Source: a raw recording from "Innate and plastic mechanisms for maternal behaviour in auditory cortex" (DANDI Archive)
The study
The authors image calcium in excitatory or inhibitory neurons of the auditory cortex of female mice while playing pure tones, recorded pup distress calls, or calls morphed in tempo. They ask how much of the cortex's sensitivity to pup calls is innate, and how experience with pups and oxytocin shape it.

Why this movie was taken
It is one of many recordings in a collection comparing cortical activity before and after virgin females are co-housed with a mother and litter. This C57BL/6 female is pup-naive, before co-housing. Prototypical pup calls (those with the most common interval between syllables) were played during the recording, but sound times are not stored, so no change can be tied to a particular call. In vivo two-photon imaging of a calcium indicator (not named) in excitatory neurons; a cell brightens as calcium rises with firing. One grey panel, 232 frames about 0.26 s apart, 0 to 59.14 s, excerpted from the middle of a longer recording (raw frames 536-769 of 1220). A 3-frame running mean (0.8 s) and slight smoothing blur fast events. Fixed contrast, gamma 0.7; motion and bleaching not corrected; scale not recorded; orientation may be rotated or mirrored. The excerpt was not chosen for its content and may be uneventful.

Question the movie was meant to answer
Do excitatory neurons in a pup-naive female's auditory cortex change in calcium signal while prototypical pup calls are played, and if so, which cells and when?

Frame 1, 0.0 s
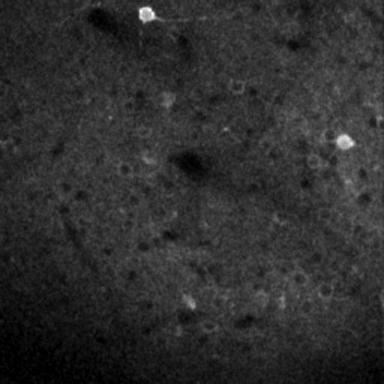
This is a patch of auditory cortex in a living, pup-naive female mouse, where excitatory neurons carry a calcium indicator. Sound reaches these cells through the thalamus and neighbouring cortical neurons. When a cell fires, voltage-gated channels admit calcium, which binds the indicator and brightens the soma within a fraction of a second, then fades as pumps clear it. Local inhibition normally keeps such firing sparse. The experiment asks whether prototypical pup calls already engage these neurons before the female has lived with pups.

At this moment most labelled neurons look quiet: their somata are faint rings around dark centres, as expected when the indicator sits in the cytoplasm and is kept out of the nucleus. The diffuse glow between them probably comes from dendrites and axons, while the larger dark patches and the elongated streak are probably blood vessels, and the small dark spots unlabelled cells or vessels in cross-section. Two somata are far brighter and filled throughout, with thin neurites leaving them. They could be firing strongly, but a filled nucleus also suits heavy indicator expression or an unhealthy cell with chronically high calcium. A single frame cannot separate these; a bright cell counts as active only if its signal rises and falls.

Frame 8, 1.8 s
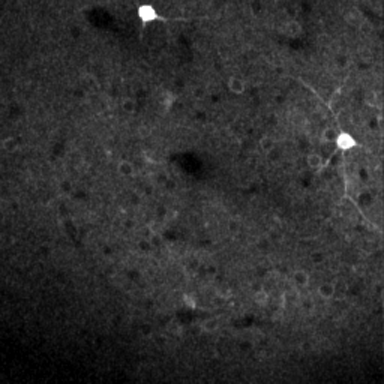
Both bright neurons probably fired, about a second apart. The one near the vessel climbs first, reaching the display's ceiling by about 0.5 s, so any later rise in it would be hidden; its long neurite peaks near 0.8 s and then fades. The other holds steady until 1.0 s, then its soma brightens by at least 60% through 1.8 s as its branching dendrites rise about threefold. A burst of spikes spreading back into the dendrites could open voltage-gated calcium channels there and raise calcium across the whole cell.

Tissue movement may contribute, because one quiet ring-shaped soma nearby sharpens over the same second. The dendrites light up together with the soma, though, and the other neighbour gains only about a fifth, so focus alone is the weaker explanation.

A third, smaller soma just above the lower elongated vessel peaks near 0.5 s and loses about a third of its signal by 1.8 s. The plane drifts meanwhile, so this could be calcium clearance or depth. Most other neurons show no clear transient, so activity is sparse and staggered, and may be call-driven or spontaneous.

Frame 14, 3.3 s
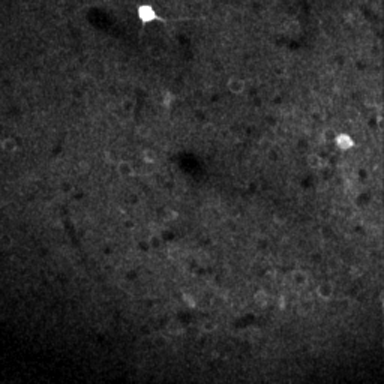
The neuron with the branching dendrites is probably clearing calcium after its burst. Its arbor falls to near its starting level within about a second of the peak, while the soma fades more slowly, losing roughly two thirds of its rise by 3.3 s and staying far brighter than its neighbours. Thin dendrites can clear calcium faster than a soma because they have more membrane per volume, so that order suits a decaying transient.

Tissue movement contributes less clearly. One quiet ring-shaped soma nearby weakens a little and vessel outlines shift, but neither neighbour disappears as the arbor does. The other bright neuron stays at the display ceiling, so its soma cannot be judged; its long neurite is weaker than at its 0.8 s peak, which also suits clearance.

The soma above the lower elongated vessel keeps fading. Slow drift of the plane could explain that as well as calcium clearance, so there is still no sign of a shared response to the calls.

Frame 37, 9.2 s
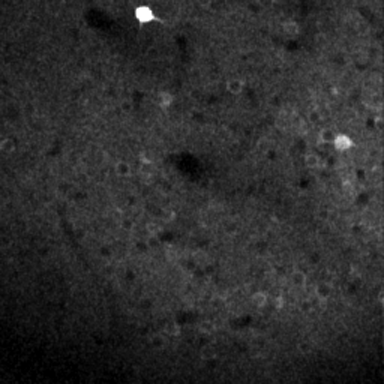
A previously faint excitatory neuron beside the small vessel near the top probably fires. Its soma is flat until 7.7 s, rises more than threefold by 8.4 s as a bright ring around a darker nucleus, loses half of that within about 0.3 s and is mostly faded by 9.2 s. A quick rise followed by slower clearance suits a brief burst of spikes. Nearby somata do not brighten with it, so focus alone is a weaker explanation. This is the best candidate yet for a transient in an ordinary, sparsely active cell, but whether a call drove it is unknown.

The once-branching neuron drifts down unevenly towards its starting level, so the tail of its transient may take several seconds to clear, on top of a high baseline from heavy expression or raised calcium.

The other bright neuron dips below the display ceiling around 5.6–6.7 s with its neurite faint. Soma and neurite then recover together by 7.2–7.4 s. Renewed firing would do this, though a shift in depth could too. Most other cells stay quiet.

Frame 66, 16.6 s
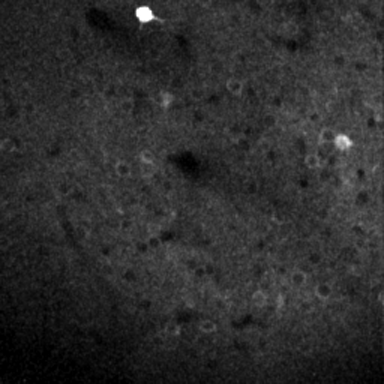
The bright neuron beside the large vessel probably fires again near 12.3 s. Its soma is too close to the display ceiling to show much, but its long neurite and two thinner ones strengthen together for about half a second and then fade, as they did near 0.8 and 7.4 s. Spikes spreading into the processes would do this, though a brief shift in depth could expose several at once.

The neuron beside the small vessel near the top has already finished its transient. Its soma is back at its usual faint level by about 9.7 s, little more than a second after its peak, and stays there even when other somata sharpen again by 15.4 s. That persistence favours calcium clearance after a short burst over a focus shift.

No other neuron gives a convincing new transient. Several ring-shaped somata blur around 12.8 s and then sharpen, and their dark nuclei change with them while their brightness rises little, so tissue movement explains this better than firing. The soma above the lower elongated vessel brightens a little around 13 s, as the plane also shifts. The once-branching neuron holds nearly steady. Excitatory firing is therefore sparse here, with no sign of a shared response to the calls.

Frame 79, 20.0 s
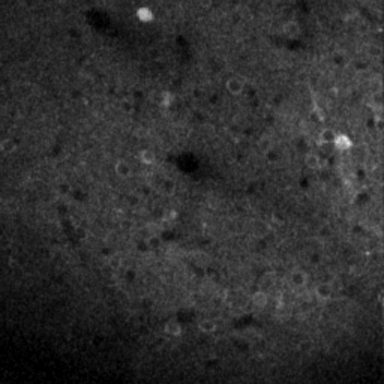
The bright neuron beside the large vessel falls clear of the display ceiling, so its signal can be judged again. It slips slowly from about 16.6 s, dims fastest between 17.9 and 18.7 s and has lost about half its brightness by 20.0 s, along with its neurites. Calcium pumps clearing the cell after prolonged firing would give such a fall, but so would the soma slipping partly out of focus. The tissue does shift: vessel outlines change and several quiet ring-shaped somata sharpen. The other bright neuron stays nearly level, which weakens a uniform loss of signal but does not exclude an uneven shift in depth.

A slender structure beside the lower group of ring-shaped somata brightens around 18.9–19.5 s and has faded by 20.0 s. It may be a dendrite or edge of a soma with a brief calcium rise. Near the other bright neuron, a thin process, probably a dendrite, emerges by 20.0 s, perhaps just entering focus.

The diffuse glow between the cells, probably from dendrites and axons, rises by about 4–5% across the field by 20.0 s. Shared calcium entry into many fine processes would do that, but so could a shift in depth. Ordinary somata show no shared rise, so a population response to the calls remains unsupported.

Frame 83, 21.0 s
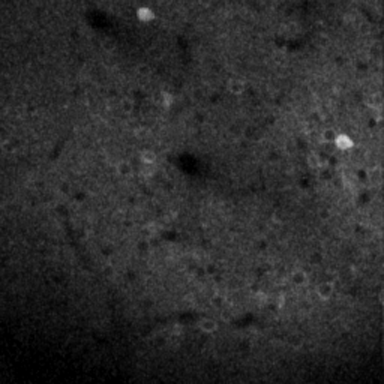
The tissue appears to have moved to a slightly different depth, and there is no clear new firing. The thin process near the once-branching bright neuron is present at 20.2 s, mostly gone by 20.5 s and barely traceable at 21.0 s. Over the same second, several quiet ring-shaped somata lose their outlines and a narrow vessel on the far side of the field shows as a longer dark streak. Calcium clearance would not redraw a vessel, so the process was probably a dendrite that passed through focus, as suspected, though a small calcium change within it cannot be excluded.

The once-branching neuron stays bright and nearly level, again pointing to a high baseline. The bright neuron beside the large vessel dims a little further and does not regain its neurites, which fits slow calcium clearance, but this shift in depth could also contribute. Ordinary somata show no shared rise, so a response to the calls remains undetected.

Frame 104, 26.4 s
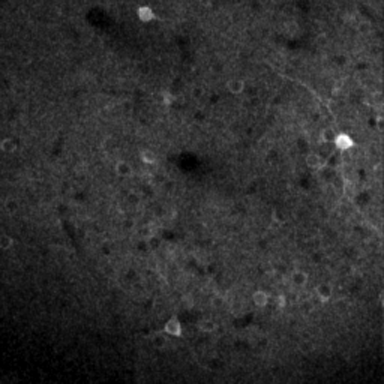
Two distant excitatory neurons probably fire together after a mostly quiet stretch. From 26.1 to 26.4 s the once-branching neuron's soma brightens by about 45%, and its long, curved dendrite and descending branches reappear. The surrounding quiet rings hold their brightness, and the plane looks much as it did around 14–18 s, when the arbor was invisible. Spikes spreading into the dendrites therefore explain this better than movement, and the match with 1.8 s supports a burst then too.

A triangular soma below the lower elongated vessel, probably a pyramidal neuron, rises over the same frames. It was only a faint ring before, and now outshines its neighbours around a still darker nucleus and shows short processes, while the ring-shaped soma next to it does not brighten. A thin process further along, toward the centre of the field, lights up with it and may be its apical dendrite.

The neuron beside the large vessel also brightens a little and regains a short neurite. The diffuse glow rises 2–3%. Shared input from the thalamus or neighbours could join these cells, whether or not a call drove it; one coincidence could also be chance.

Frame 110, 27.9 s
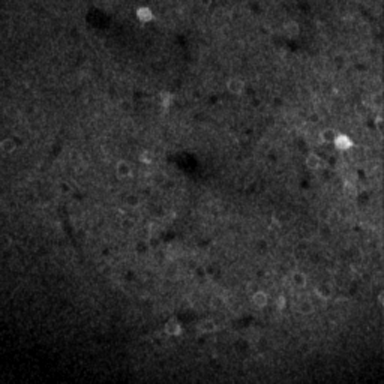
Both neurons that fired together now peak and clear calcium together. The triangular soma and the once-branching soma are each brightest at 26.9 s, when the latter is about 70% above its resting level, and each loses half its rise in roughly half a second. By 27.9 s the triangular cell is a faint ring with a brighter edge, while the ring-shaped somata nearby keep much of their brightness and outline. Pumps probably clear the load left by a short burst.

The once-branching neuron's arbor persists to 26.9 s, thins at 27.1 s and is mostly gone by 27.4 s, ahead of its soma, as it was after its first burst. Fast clearance from thin dendrites suits that order, so a change in depth is not needed to explain the loss. Its soma returns toward a resting level still far above its neighbours, which fits a real transient on a high baseline.

Two cells rising and falling in step make common input plausible, but no other soma clearly joins them, so there is no evidence of a broad call response.

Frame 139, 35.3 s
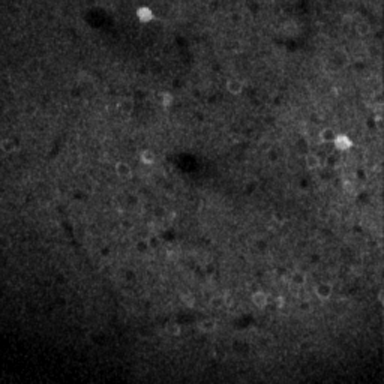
The bright neuron beside the large vessel probably fires a strong burst, giving the clearest transient so far. Its soma fades slowly through 31.7 s, then jumps to about the display ceiling by 32.8 s, with a long process on one side and a fainter one on the other. By 34.1 s most of the process is lost, and by 35.3 s the soma has dimmed substantially, leaving a short stub. Spikes admitting calcium quickly, followed by slower pumping, fit this course.

Some depth shift may help expose the processes, but the once-branching neuron stays level without its arbor and quiet somata do not brighten together, so movement alone is unlikely. This makes calcium clearance a likelier main cause of the cell's fade after 17.7 s than I allowed, though its filled nucleus may still reflect heavy expression.

The triangular neuron weakens further, supporting its earlier transient. One cell bursting alone suggests sparse firing, whether call-driven or spontaneous.

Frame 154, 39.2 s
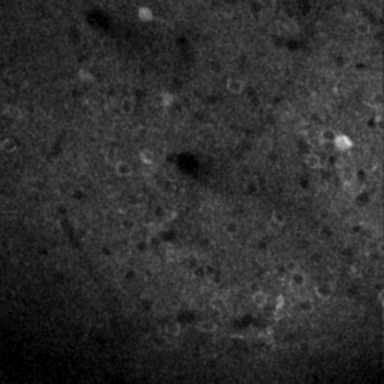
A dendrite, or a small cluster of processes, in the lower group probably takes up calcium between 38.4 and 39.2 s. The slender structure there, probably the one that brightened near 19 s, is steady until 38.4 s, then strengthens and lengthens. A beaded line extends from both its ends, and a thin, nearly horizontal process appears beyond it beside a small bright spot. The adjacent ring-shaped somata do not brighten, so local spiking or dendritic calcium entry is plausible. The pieces may belong to one neuron, but their continuity is unclear. A faint soma far away, on the opposite side of the field, also emerges, so a focus shift could contribute; a decay while neighbours stay sharp would favour calcium.

The bright neuron beside the large vessel keeps fading gradually as the other bright neuron stays nearly level. This supports slow calcium clearance after its burst. Most other somata remain quiet, with no shared call response evident.

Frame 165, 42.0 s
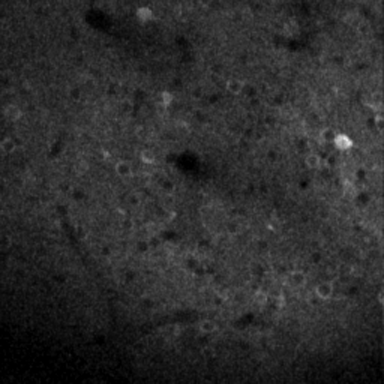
A neuron at the lower edge of the lower group probably fires a brief burst. Its roughly triangular soma, with several tapering processes, peaks at 39.7 s, is a third dimmer by 40.2 s and has lost three quarters by 41.0 s. I earlier called this a dendritic event, but the small bright spot was probably part of this soma, and the neighbouring processes may be its dendrites. The slender structure fades with it while several ring-shaped somata stay visible, which favours calcium clearance.

A faint round soma just below the central vessel rises from 39.9 s, peaks at 40.4 s and is mostly gone by 41.0 s, about 0.7 s after the triangular cell. Brief firing fits, though passage through focus could also explain it.

The diffuse glow of dendrites and axons rises by about 7% across the whole field near 40 s and is back near its usual level by 42.0 s. Two somata and the surrounding fine processes rising within a second could mean shared input to this patch. The tissue also shifts: around 41.0–41.5 s one ring-shaped soma sharpens and shows a process, while another blurs by 42.0 s, so depth may add to the glow.

The neuron beside the large vessel keeps dimming. Most ordinary somata do not rise, so a shared call response is possible but not shown.

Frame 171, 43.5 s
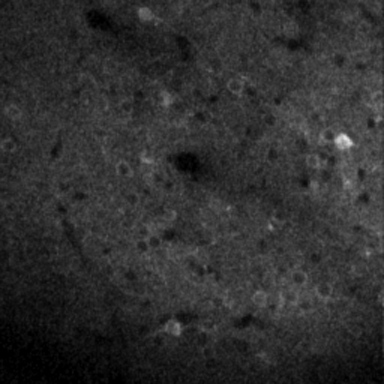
The triangular neuron below the lower elongated vessel, the one that fired near 26.9 s, probably fires again at the end of this interval. Its soma is only a faint ring at 42.8–43.3 s, then brightens abruptly by 43.5 s at the same place, with a faint process extending from the same side as before. Rapid calcium entry during a spike burst fits this rise, and its dimmer nucleus suits an ordinary healthy cell.

The diffuse glow climbs about 6% across the field between 43.0 and 43.5 s. Shared calcium entry into dendrites and axons could do this, but so could movement. The tissue does shift in depth, mostly from about 42.5 to 43.0 s: a ring-shaped soma near this cell weakens while others in the lower group sharpen, and the small bright spot vanishes and returns with a second fragment, supporting a process crossing focus. Because the soma jumps far more than anything around it, firing is the likelier cause.

The neuron beside the large vessel regains a short neurite without its soma brightening, again suggesting movement. The once-branching neuron stays level, unlike at 26.9 s, so these two cells do not always fire together. A shared call response is not shown.

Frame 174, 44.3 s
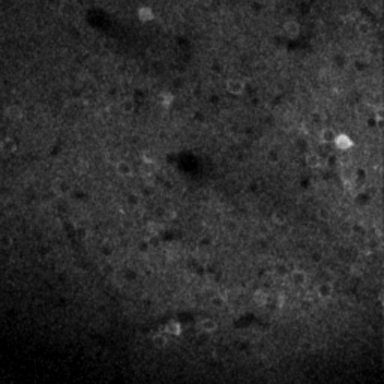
The triangular neuron is probably already clearing calcium from its second burst. Its soma peaks at 44.0 s and by 44.3 s has lost more than a third of its rise, though it still outshines its neighbours. A brief burst followed by pumping fits this fast turn, much as it did after 26.9 s, but the tissue is moving and may add to the loss. The diffuse glow falls over the same half second to slightly below its usual level, which calcium clearance alone would not give, so depth is changing.

Two ring-shaped somata emerge beside this cell, one on either side, by 44.0–44.3 s. They could be weakly active neighbours, but they have dark nuclei and appear as the active cell's faint process disappears, the small bright spots in the lower half of the field vanish and the neuron beside the large vessel loses its neurite. Quiet cells entering the focal plane explain this better than a local group firing together. The once-branching neuron stays nearly level, and a shared call response remains unsupported.

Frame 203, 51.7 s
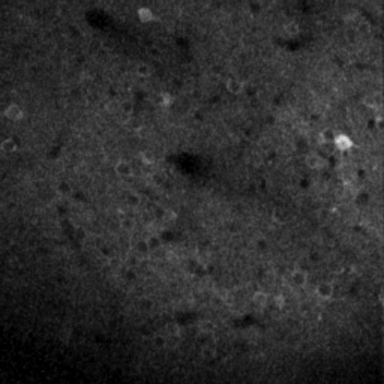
The triangular neuron finishes clearing the calcium from its second burst. Its soma falls from bright at 44.3 s to a faint ring by 45.6 s and stays faint, close to its level before 43.3 s. The ring-shaped neighbour on its vessel side remains visible at 45.6 s and again at 49.2–50.4 s without the active cell recovering, which favours firing followed by pumping over a focus shift. Two similar bursts about 17 s apart, each over in one to two seconds, suit a healthy cell that fires now and then.

A ring-shaped soma at the edge of the lower group may fire briefly later. Its cytoplasm brightens around a dark nucleus at 50.4 s and is weaker by 51.7 s, while adjacent rings change less. It also sharpened around 41 s as the tissue shifted, so depth could account for much of this.

A forked dendrite in the far upper part of the field appears at about 45.6–46.1 s and fades; brief calcium entry or passage through focus could explain it. The neuron beside the large vessel rests at its lowest level so far, and the once-branching neuron stays steady at its high baseline. Somatic activity remains staggered, with no shared call response evident.

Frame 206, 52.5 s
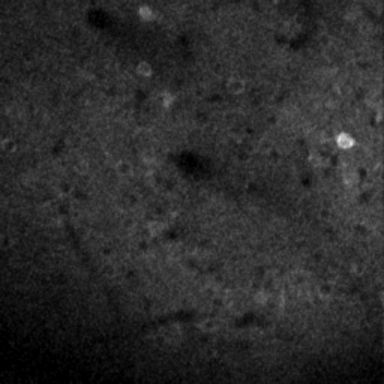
The cortex mainly shifts in depth, and one neuron may fire. Ring-shaped somata in the lower group, at the field's edge and beside the once-branching bright neuron fade between 51.7 and 52.5 s, while narrow vessels lengthen into darker streaks. Calcium clearance would not redraw vessels, so these cells are probably leaving the focal plane.

Against that loss, a soma between the large upper vessel and the central vessel brightens. Its faint ring around a dark nucleus strengthens from 51.7 s and stands out by 52.2–52.5 s, with a paler centre. Calcium entry from a few spikes could do this, but the plane moving onto cytoplasm above or below the nucleus fits equally well; a slow decay in a steady plane would favour firing.

The once-branching neuron loses its short neurite but stays bright. Its centre is only slightly dimmer than its rim, unlike the clearly dark nuclei of the quiet rings, so the nucleus still looks largely filled with indicator. No shared call response is evident.

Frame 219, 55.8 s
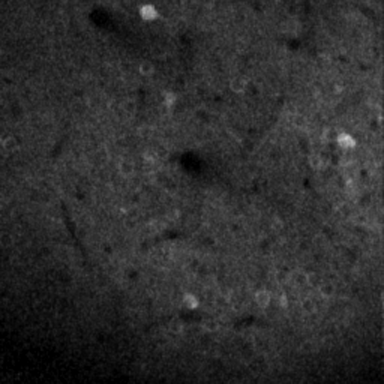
The neuron beside the large vessel probably starts to fire again while the tissue moves more than at any earlier time. Its soma begins to brighten by 54.8 s and fills out by 55.8 s.

A second soma, just above the lower elongated vessel, also brightens. It emerges as an elongated patch from about 54.0 s and turns into a full, round, bright soma by 55.8 s. It lies on the opposite side of the vessel from the triangular neuron that fired at 43.5 s and is probably the soma that was bright at the start. Calcium entry could explain the rise, but the change from an edge to a whole cell suggests the plane is moving to its middle, as the once-branching soma dims. The two rises together are therefore weak evidence of shared firing.

The ring-shaped soma between the large upper and central vessels is brightest at 54.3 s, then fades by 55.8 s. That suits clearance after brief firing, but focus is also changing: rings beside the once-branching neuron sharpen around 54.8 s and blur by 55.8 s, as a thin, straight process, probably a dendrite, appears near the central vessel. A call-driven response remains unproven.

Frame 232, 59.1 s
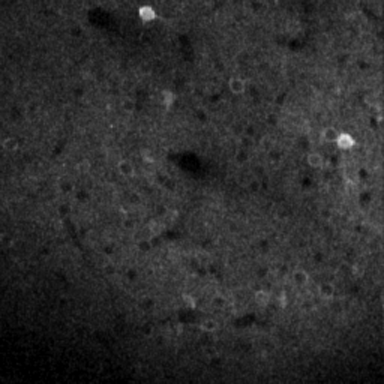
The neuron beside the large vessel is active again at the end. Its soma dips near 56.3 s, when the tissue is furthest from its usual position, then climbs unevenly to its brightest level since about 35 s, with a thin neurite. The climb outlasts the displacement, so renewed calcium entry is the likelier cause.

The soma above the lower elongated vessel cannot be read so clearly. It peaks at 56.3 s, just as the once-branching soma is dimmest, loses half its signal by 57.3 s and remains a weaker, elongated patch to the end, still well above its level at 53 s. Depth probably makes the peak; some firing may lie beneath it.

The once-branching neuron returns to its usual level from 56.8 s as adjacent rings sharpen, which suits its soma re-entering the plane rather than firing. A ring between the upper and central vessels, probably the cell I suspected of firing near 52 s, strengthens again to 57.9 s and is nearly gone by 58.6 s, while the tissue is still settling. Its two peaks flank the largest displacement, so focus now looks likelier for its earlier rise too.

Overall, a few neurons change, mostly at staggered times. Without sound times, neither call-driven nor spontaneous firing can be excluded.

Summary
Excitatory neurons in auditory cortex receive sound-driven input through the thalamus and from cortical neighbours, and firing there is usually sparse (PMC5830453). Spikes admit calcium, which brightens the indicator; pumping then dims it. Here most labelled neurons stayed faint, nucleus-sparing rings, and a few probably fired. A soma beside the small upper vessel peaked at 8.4 s and was back to rest by 9.7 s. The once-branching neuron rose by at least 60%, dendrites included, at 1.8 s and again at 26.9 s, on a high baseline. A triangular neuron below the lower elongated vessel peaked with it at 26.9 s and fired again at 44.0 s. A second triangular neuron peaked at 39.7 s, and a soma below the central vessel at 40.4 s. The neuron beside the large vessel sat at or near the display ceiling until about 17.7 s, faded, jumped again by 32.8 s, was weak at 44.3 s and recovered from 54.8 s. The diffuse glow of fine processes rose by about 4–7% near 20, 40 and 43.5 s. Tissue movement through focus repeatedly changed rings, processes and vessel outlines, most strongly after 52 s.

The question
Partly. Some excitatory neurons in this pup-naive female very probably changed their calcium signal during the recording with calls. The strongest evidence is the neuron beside the large vessel (rise by 32.8 s, weak at 44.3 s), the triangular neuron (26.9 and 44.0 s), the once-branching neuron (1.8 and 26.9 s), the upper neuron (8.4 s) and the second triangular neuron (39.7 s); their neighbours did not rise with them. The soma below the central vessel, the soma above the lower elongated vessel and the ring between the upper and central vessels are weaker candidates, because focus also shifted. The movie cannot say whether calls drove any of these: sound times are missing, and spontaneous firing would look the same. Ordinary somata showed no broad shared rise, but the glow did rise across the field several times, so a weak population response cannot be excluded.

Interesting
1. The triangular and once-branching neurons rose and fell together at 26.9 s, yet only the triangular cell fired at 44.0 s. Across the movie, the glow away from active cells was on average about 2.4% higher around seven times of cell firing than at typical times, more than shifting those times would give. Shared input, perhaps sound-driven, could explain this; so could arousal or movement that also shifts depth. Confidence is moderate in the coincidence and low in its cause. Logged calls, silent trials and a calcium-independent marker would separate these.

2. The neuron beside the large vessel faded for roughly ten seconds after 32.8 s, whereas most others lost half their rise within a second. Continued firing, heavy indicator expression buffering calcium, or poor health could explain this. I am fairly confident of the slow fade, not its cause. Targeted electrical recording would test it.

3. The once-branching neuron has a largely filled nucleus but still gave two clear transients that included its dendrites. Elsewhere, nucleus-filled cells expressing one common indicator were less responsive (PMC9699699), so this cell is at least not silenced. Confidence is moderate. A depth stack and calcium-lifetime or ratiometric imaging would help.

